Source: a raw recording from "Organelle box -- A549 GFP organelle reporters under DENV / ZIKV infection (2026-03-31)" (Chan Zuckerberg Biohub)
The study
Live A549 human lung adenocarcinoma cells, each well carrying one GFP-tagged organelle marker, were imaged in 3D every 6 hours on a spinning-disk confocal: two uninfected wells, one Dengue-infected and one Zika-infected well per marker.

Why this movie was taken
It is one of 9 fields with this marker from Zika well D3; uninfected wells A3 and B3 (17 fields) and Dengue well C3 (9 fields) allow comparison. It was not chosen for what it shows. Left panel: GFP-tagged EEA1, a marker for early endosomes, as a maximum projection that may not span the cells' whole depth. Right panel: label-free phase of the same field, one plane. Only 4 frames, at 0, 6, 12 and 18 h after the first; filming began a few hours after virus was added, exact delay and dose not given. 0.352 µm per pixel. Contrast is fixed, gamma 0.7; the brightest parts can saturate. No correction for bleaching, drift or focus. No channel reports which cells are infected, and cells can move, divide or detach unseen between frames. Fields of one well may overlap and are not independent replicates.

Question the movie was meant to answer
In a well given Zika virus, do the EEA1 signal and the cells' number, shape or appearance in phase change over 18 h, and if so, how do they compare with uninfected wells?

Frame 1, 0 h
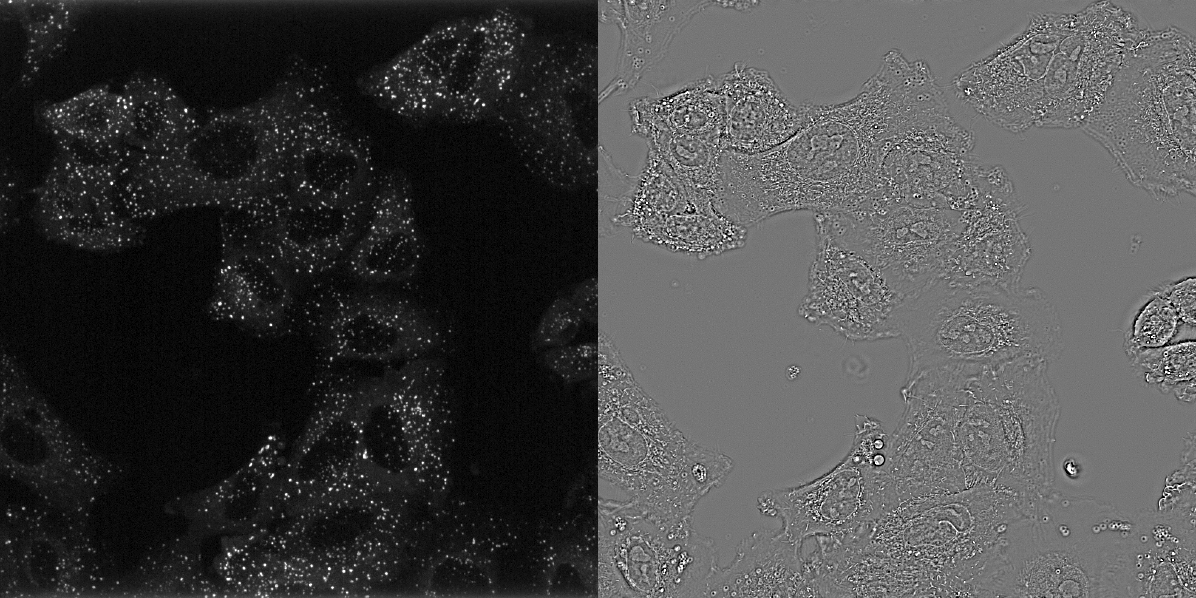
These A549 lung epithelial cells are sorting freshly internalised cargo through early endosomes, which GFP-EEA1 marks as many separate puncta scattered through the cytoplasm. EEA1 is known to bind Rab5 and the lipid PI3P on these membranes and to tether them for fusion; cargo then recycles or moves on to late endosomes. The dim haze between puncta, which leaves the nuclei dark, is probably unbound cytosolic EEA1.

Zika is known to enter by clathrin-mediated endocytosis, fuse from acidifying endosomes and then replicate on remodelled ER. Filming began hours after virus was added, so much of the first entry has probably passed. The experiment therefore mainly asks whether replication, spread or the host response later alters endosomes or cell survival.

At this first time point most cells are flat and well spread, joined in islands with open substrate between them, and their nuclei and granular cytoplasm look intact in phase. Endosomes vary between cells: many have dispersed puncta, while one cell at an island's edge gathers them on one side of its nucleus. Such differences could reflect expression, polarity or thickness. A compact, refractile pair may be recently divided or poorly attached cells. Nothing here identifies infected cells, so this is a starting state, not an uninfected baseline.

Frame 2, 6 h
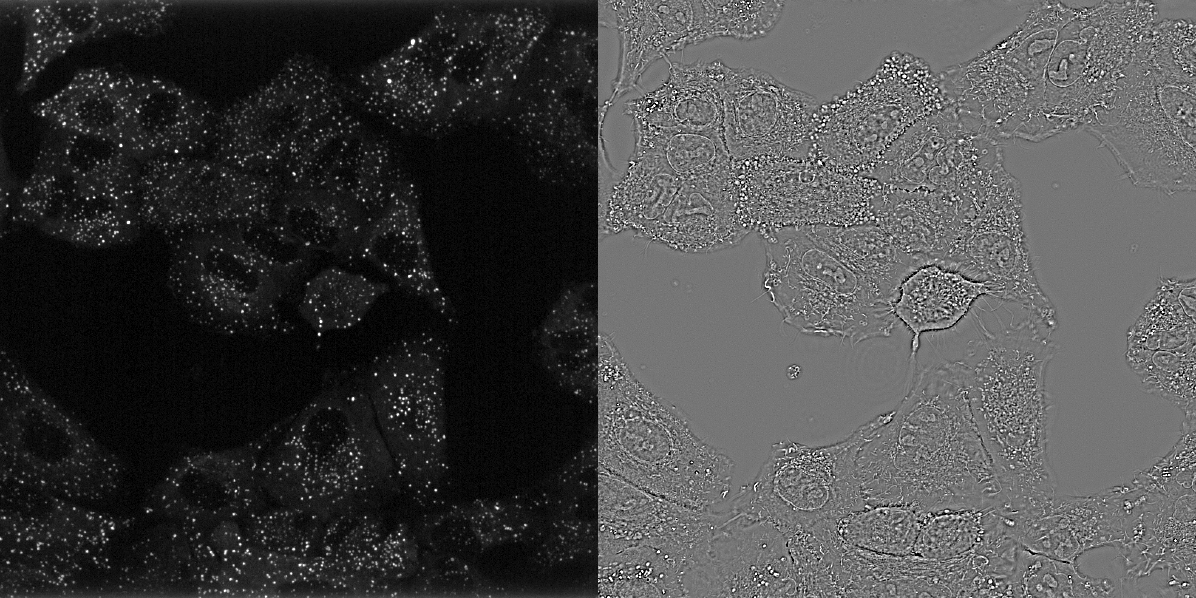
The cells have kept moving and reshaping while their early endosomes remain separate and abundant. Cells now cover about 73% of the field, up from 61%, yet EEA1 puncta stay near 9 per 100 µm² of cell with unchanged brightness, so nothing suggests field-wide collapse, clustering or swelling. The clearest event is at the link between the upper and lower islands: a compact cell now sits near where a flat one lay, with thin fibres still anchored to the substrate and neighbours. No nuclear outline shows in phase and EEA1 haze fills the body without a nuclear shadow, so it may be rounding for early mitosis, though simple retraction that lifts cytoplasm over the nucleus would look the same. Its puncta are about as dense and bright as in flat cells, so it is not obviously dead.

Elsewhere, the island-edge cell has spread, though many of its endosomes still lie beside the nucleus, which favours cell polarity over a transient crowding. In the lower island, two compact cells lie side by side with a nucleus each, probably recent daughters. Two adjacent upper-island cells now carry refractile granules along their margins and finer, dimmer EEA1 puncta. They could be daughters of an unseen division, or stressed cells. Uninfected cells in this experiment show similar granular margins, so nothing ties these changes to Zika.

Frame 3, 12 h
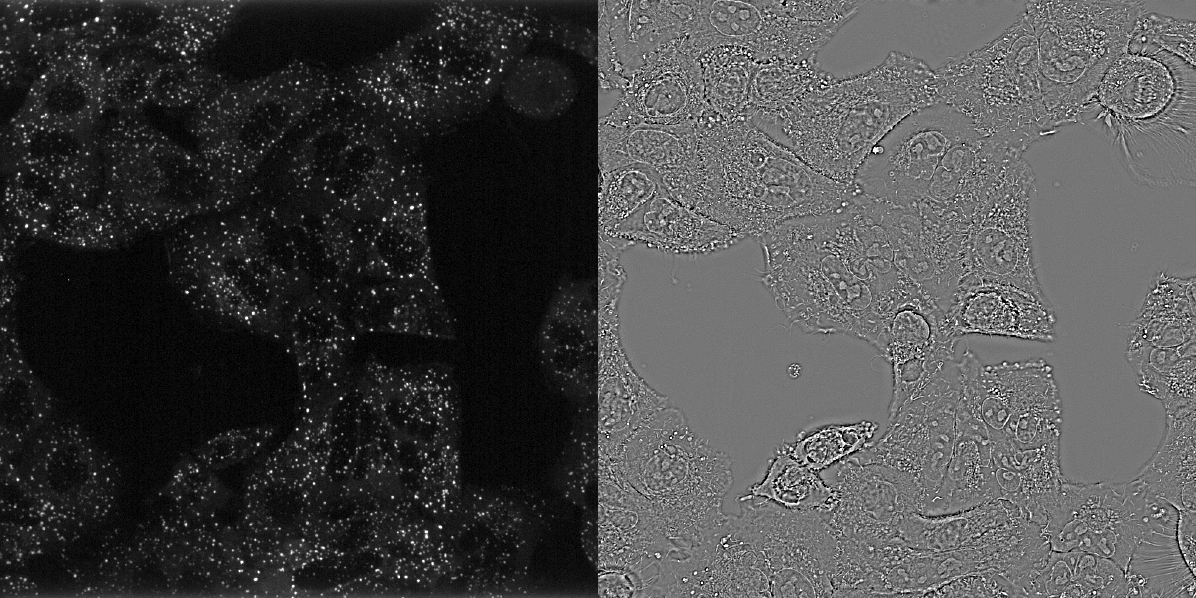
The population is still dividing and spreading, with its early endosomes intact. At the upper island's far edge, one cell has rounded up on a fan of retraction fibres, with no clear nuclear outline and a band-like centre that could be aligned chromosomes. This is probably mitosis, perhaps metaphase. Its EEA1 is mostly diffuse: puncta are less than half as dense as in the flat cell beside it and about half as bright. In dividing U2OS cells Rab5 endosomes persist, but those on the spindle carry less EEA1 than those in the cytoplasm (PMC6163544), so EEA1 may have left some membranes here, though a tall cell extending beyond the imaged depth could look the same. A second rounded cell with retraction fibres is cut by the lower edge of the field. Compact neighbouring pairs at the island edges are probably recent daughters.

The two islands are joined again on one side. Two compact cells, each with a nucleus and EEA1 puncta, now flank the place where the single compact cell stood, about 30 µm apart. They may be its daughters, which would make that cell's rounding mitotic, but no division was seen and neighbours could have moved in. The granular margins of the two upper-island cells have softened, which argues against progressive stress.

Elsewhere EEA1 puncta remain discrete, and the island-edge cell's perinuclear cluster persists with brighter puncta. No cytopathic effect is evident, but infection in individual cells remains unknown.

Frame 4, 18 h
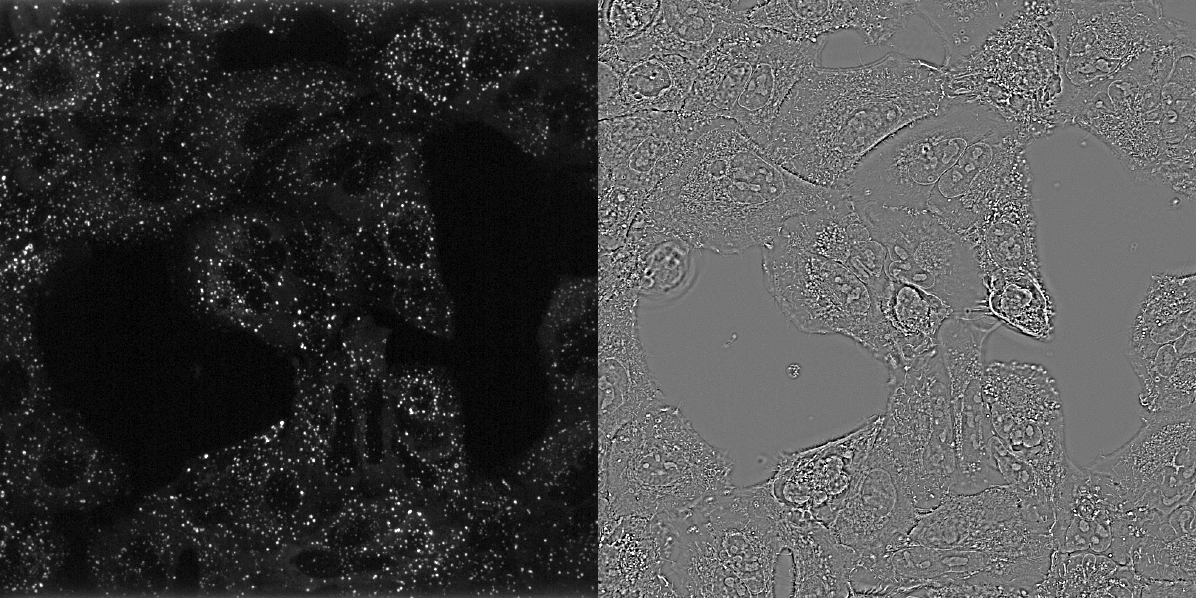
The population has kept growing and closing its gaps: cells cover about 82% of the field, against 61% at the start, while EEA1 puncta stay near 10 per 100 µm² of cell. The rounded cell on retraction fibres has been replaced by flat, puncta-bearing cells, so it probably finished mitosis, with EEA1 back on daughter endosomes, though the division itself fell between frames.

A few cells look contracted. The two compact cells flanking the link between islands have not spread out; one is now more refractile, with a wrinkled nucleus and relatively weak EEA1 puncta. A thick cell at the lower island's edge, where a compact pair lay, holds several rounded bodies that could be nuclear lobes, overlapping nuclei or vacuoles. Slow respreading after division or injury could each explain these.

In two granular cells EEA1 endosomes form rings. Near the former rounded cell the ring probably surrounds the nucleus. In the lower island it surrounds a granular zone beside a lobed or multiple nucleus, at a radius of roughly 5 to 7 µm, so those endosomes probably gather around a juxtanuclear organelle cluster, such as the Golgi and centrosome. Zika builds a perinuclear replication factory (PMC5915449), but nothing here reports one. The island-edge cell still keeps its bright endosomes on the side of the nucleus facing the gap, so its polarity has held. A blurred round body with almost no EEA1 at the left gap is probably a lifted cell or a fragment of one.

Most cells stay flat with discrete endosomes, so no widespread cytopathic effect is visible by 18 h.

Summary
Early endosomes in these A549 cells receive internalised cargo and sort it for recycling or degradation. EEA1, known to bind Rab5 and PI3P there, tethers them for fusion. Throughout the movie most cells kept many separate EEA1 puncta in the cytoplasm, so the compartment persisted while the cells moved, reshaped and probably divided. Puncta show where endosomes are, not how fast cargo moves.

At 0 h, flat cells formed islands with open substrate between them. By 6 h a compact cell with thin attachments stood at the link between two islands; by 12 h two compact cells flanked that site, possibly its daughters, and at 18 h they were still compact. Also at 12 h, a rounded cell on retraction fibres, probably mitotic, had mostly diffuse EEA1. By 18 h flat, puncta-bearing cells lay there, consistent with completed division, although none was filmed. Cells covered more substrate by then, through spreading, division, immigration or a mixture. Two cells had rings of endosomes at or beside the nucleus, and one round body had probably lifted off.

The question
This movie answers the question partly. From 0 to 18 h, EEA1 stayed punctate, at about 9 to 10 detected puncta per 100 µm² of cell, with almost unchanged median brightness. Cell cover rose from about 61% to 82% of the field, and a rough eye count suggests nuclei rose from about 25 to over 40. Most cells stayed flat in phase; rounding was local and compatible with mitosis. A few contracted, granular cells at 18 h are the main candidates for a late change, too few to establish a trend.

Three uninfected fields from the two control wells behave alike: cover rose by 11 to 22 percentage points and punctum density stayed near 10 per 100 µm². They also contain compact cells on fibres, granular margins and paired nuclei. Puncta were somewhat dimmer in this field than in those controls, but already at 0 h, so this may be a difference between wells. No Zika-specific change is therefore supported over 18 h. That does not show the cells were uninfected: in other A549 cultures at a multiplicity of 1, Zika-induced rounding begins around 24 h after infection and detachment is complete near 60 h (PMC9431523). Infected cells are unidentified, only one well had Zika, and no frame precedes virus addition.

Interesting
1. Endosome rings at 18 h. In a lower-island cell, bright puncta encircle a granular zone beside a lobed or multiple nucleus; in another cell near the earlier rounded one they probably encircle the nucleus. A Golgi and centrosome cluster, a Zika replication factory or thickening could do this. The pattern is clear, its cause uncertain. Staining for Golgi and for Zika NS proteins or double-stranded RNA, with punctum profiles compared against uninfected wells, would test it.

2. EEA1 in the rounded cell at 12 h. Puncta were less than half as dense as in a flat neighbour and about half as bright, suggesting EEA1 leaves some endosomes in mitosis and rebinds afterwards. I am fairly sure of mitosis, less of membrane release, because much of the cell may lie outside the imaged depth. Full-depth imaging every few minutes, with DNA and Rab5 or PI3P markers, would decide.

3. Paired nuclei. In the upper island, two adjoining nuclei seem to share one smooth cell outline from 6 h onward. This could be failed cytokinesis, fusion or two overlapping cells. Another close pair, present at 0 h, had a visible cell border between them by 12 h, so an apparent pair need not be one cell. Uninfected fields show such pairs too. Membrane and DNA labels, with counts in all wells, would test any link to infection.

